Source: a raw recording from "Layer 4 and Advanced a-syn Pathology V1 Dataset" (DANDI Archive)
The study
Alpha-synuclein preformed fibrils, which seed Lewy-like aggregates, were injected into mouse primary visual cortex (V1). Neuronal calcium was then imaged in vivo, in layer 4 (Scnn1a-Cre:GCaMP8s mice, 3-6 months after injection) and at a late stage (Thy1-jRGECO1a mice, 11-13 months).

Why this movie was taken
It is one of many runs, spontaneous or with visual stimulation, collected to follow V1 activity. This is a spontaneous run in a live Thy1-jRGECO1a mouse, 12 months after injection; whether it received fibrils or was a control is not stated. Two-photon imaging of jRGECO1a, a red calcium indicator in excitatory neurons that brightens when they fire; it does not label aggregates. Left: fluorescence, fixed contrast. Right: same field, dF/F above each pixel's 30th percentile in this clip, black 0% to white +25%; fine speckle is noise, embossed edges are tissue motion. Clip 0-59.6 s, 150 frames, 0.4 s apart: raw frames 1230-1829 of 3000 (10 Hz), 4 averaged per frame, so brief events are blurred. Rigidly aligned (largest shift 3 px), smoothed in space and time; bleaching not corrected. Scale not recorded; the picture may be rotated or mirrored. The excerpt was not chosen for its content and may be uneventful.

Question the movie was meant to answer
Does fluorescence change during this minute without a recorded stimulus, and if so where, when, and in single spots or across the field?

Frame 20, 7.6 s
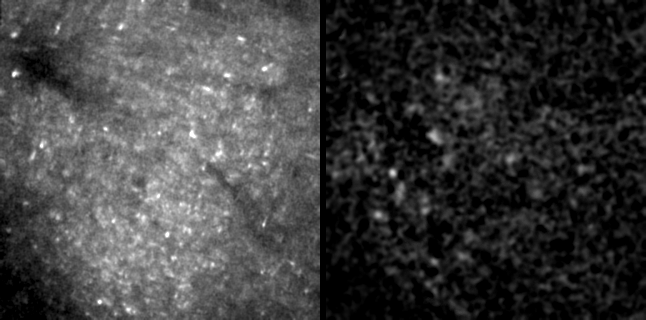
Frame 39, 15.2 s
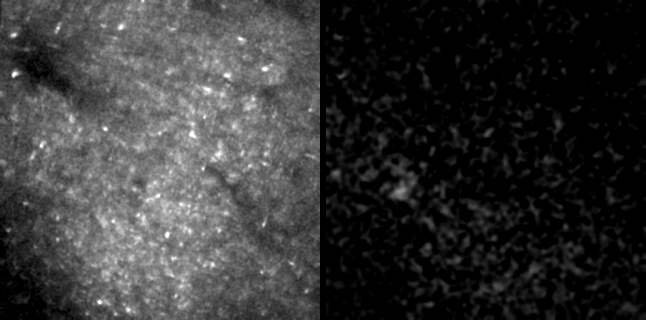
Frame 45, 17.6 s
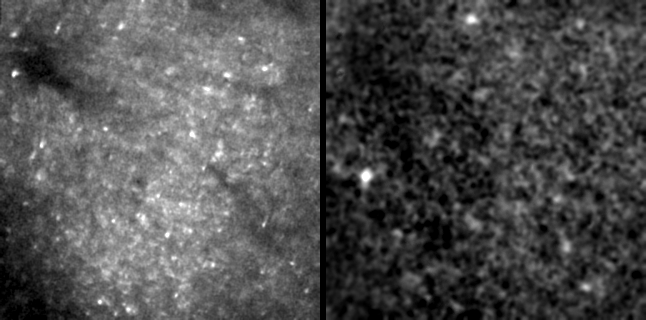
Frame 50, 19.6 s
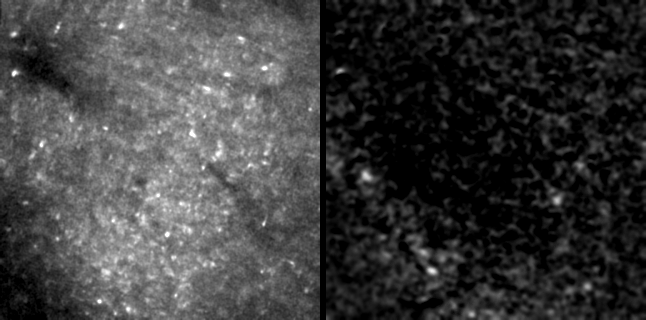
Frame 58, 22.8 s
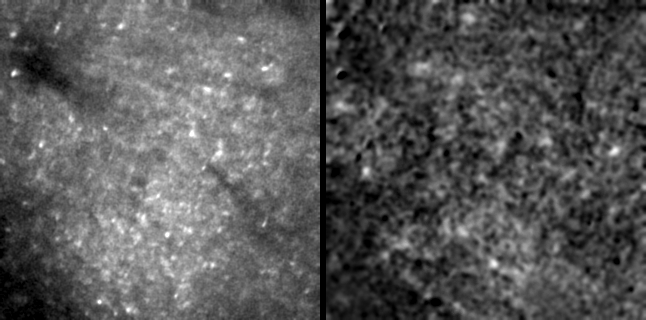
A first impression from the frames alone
Lower-edge bursts tend to come just before field-wide neuropil rises. Seen: bursts at about 6.0, 9.6-10, 16, 20.4-21.2, 26-27.6, 29.6-30.8, 41.6 and 52.8 s are each followed within about 0.4-2.5 s by a broad rise, at about 6.8, 11.2, 17.6-18, 22.4-22.8, 28.0-28.4, 32.4, 42.0-42.4 and 54.8 s. The burst usually starts while most of the field is still dark. Other sites near the lower edge also precede the rises at 36.8 and 38.8 s. Exceptions: the 48.4 s burst coincides with its rise, and the rises at 14.0 and 57.2 s have no clear preceding burst. Inference: this process may belong to an early-recruited part of the network, or receive an input that reaches it first. It need not cause the rises. Both series recur every few seconds, so many such pairings could arise by chance, and a compact site is easier to see in a dark field.

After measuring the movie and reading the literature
Lower-edge flashes: lead over field rises unproven
Bright flashes near the lower edge of this mouse visual cortex field are real, but when every flash in this one-minute clip is counted (13 by a fixed rule), their tendency to come before field-wide brightening is too weak to tell from chance.

Two tests the claim most needs could not be run: the full 10 Hz recording, and a repeat of this field (neither other movie of this mouse matches it). The cross-correlation test that could be run came out against a lead, though it would miss a weak one.

The claim is that bursts at a compact spot near the lower edge tend to come just before field-wide neuropil brightening, as if the spot were recruited early.

What is seen: the bursts are real, up to 36% bright, unclipped and unrelated to motion. Field rises up to about 10% are real too. The spot is at least two adjacent sources correlating at 0.27, and the rise listed at 54.8 s is nearly absent outside the lower edge.

The reader's list does pair forward above chance: 8 of 9 against 46%. It omits one of the two largest bursts, at 1.6 s, and another at 58.4 s. With omitted bursts restored it remains above chance, 77% against 44%, p=0.007, or 69% against 42%, p=0.02, with the 54.8 s rise dropped. These events were chosen by eye.

With bursts found by rule the lean shrinks: 8 of 13 onsets precede the reader's rises (chance 41%, p=0.071), 10 of 13 precede a field onset (chance 56%, p=0.082), and 9 of 13 peaks precede a field peak (chance 56%, p=0.25). One of nine threshold variants against the reader's rises reaches p=0.036. This site ranks first of 13 for onset-to-onset pairing but fourth on the other two measures, where the median site pairs with the reader's rises nearly as often (0.56 against 0.60). The lead-window correlation is 0.19, p=0.36, positive in the first half and gone in the second. A planted lead was found in 97% of trials at r=0.5 but 29% at r=0.3.

The strongest lagged correlation runs the other way, the spot following rises by 3.2 s (r=0.50), but it was found after looking and depends on detrending. Lower-left neuropil leads lower-right by about 0.1 s, too short to explain the gaps.

My reading, at about 70%, is that neighbouring structures burst loosely alongside a shared fluctuation. A weak genuine lead, about 15%, is not excluded. That dark backgrounds and event choice created the impression is inference; cause and mechanism are untested. This concerns one site in one minute of one mouse whose treatment is unknown; in four other movies active sites do not lead as a group.

The nearest result I opened is leader neurons in cultures; coherent V1 neuropil is known. Nothing new is established. No source paper was found.

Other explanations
1. Genuine but weak early recruitment or earlier input. For: forward lean of onsets, rank 1 of 13, reader's list. Against: cross-correlation p=0.36, absent in second half, second source alone 5 of 10. About 15%. Needs the full 10 Hz run and a repeat of this field.

2. Site follows the rises by 3.2 s. For: r=0.50, phase-surrogate p=0.012, in both halves (0.63, 0.40). Against: p=0.15 with slower detrending, found post hoc. Across this movie's 29 sites such far-lag correlations exceed the family-wise null, so it is not special to this site. About 15%, not exclusive.

3. Lower-left patch recruited early. For: lower-left neuropil leads lower-right by 0.11 s (bootstrap 0.03-0.19); local-annulus-triggered field average rises (p below 1/130). Against: annulus correlation peaks at zero lag, lead over the rest is 0.05 s with interval including zero, far shorter than 0.4-2.5 s. About 10% as a contributor.

4. Motion: rejected (r=0.05 site, -0.01 field).

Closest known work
Nearest opened: PMC3704672, 'leader' neurons firing early in network bursts. Same: the idea of a privileged early site. Differs: rat cultures on electrode arrays; no lead is established here.
PMC5519560 (opened at passages): mouse V1 neuropil fluctuations coherent to at least 200 um and correlated with cells. Same: shared neuropil signal. Differs: gratings, OGB/GCaMP6s, no seconds-long lead.
PMC8643497 (opened at passages): more spontaneous activity and whisking-related synchrony 9 months after striatal fibrils, in S1. Differs: region, route, no leader analysis.
PMC8376248 (opened at passages): ensembles in mouse V1; coactivity over days, not order.
PMC13171287 (not opened, abstract): 'soloists' and 'choristers' in macaque V1/V4.
Left as new: nothing established.

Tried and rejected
Raw and background-subtracted traces; sources apart and combined; three detrending widths; three burst thresholds; circular-shift and phase-randomised nulls; halves; planted lead; motion; tile lag maps; all active sites in five movies. In this movie 5 of 29 sites pass uncorrected p<0.05 in the lead window, 7 in the 1.2-4.4 s lag window and 8 at zero lag; the largest lead-window r (0.58) exceeds the family-wise null, but only 1 of 29 looks like a pure lead. The r=0.58 site, (253,25), peaks at zero lag. A trough preference (r=-0.35 with the site 0.8 s after the field) was not significant, p=0.25 phase, 0.13 circular.

Processing: averaging four frames to 0.4 s and 1-2-1 smoothing cannot make leads of 1-2 s but blur those near 0.4 s and shift onset estimates. The clipped dF/F panel makes isolated spots easier to see against dark, so I used the left panel. A 60 s excerpt gives few events. Not runnable: full 10 Hz run, same field in another run.

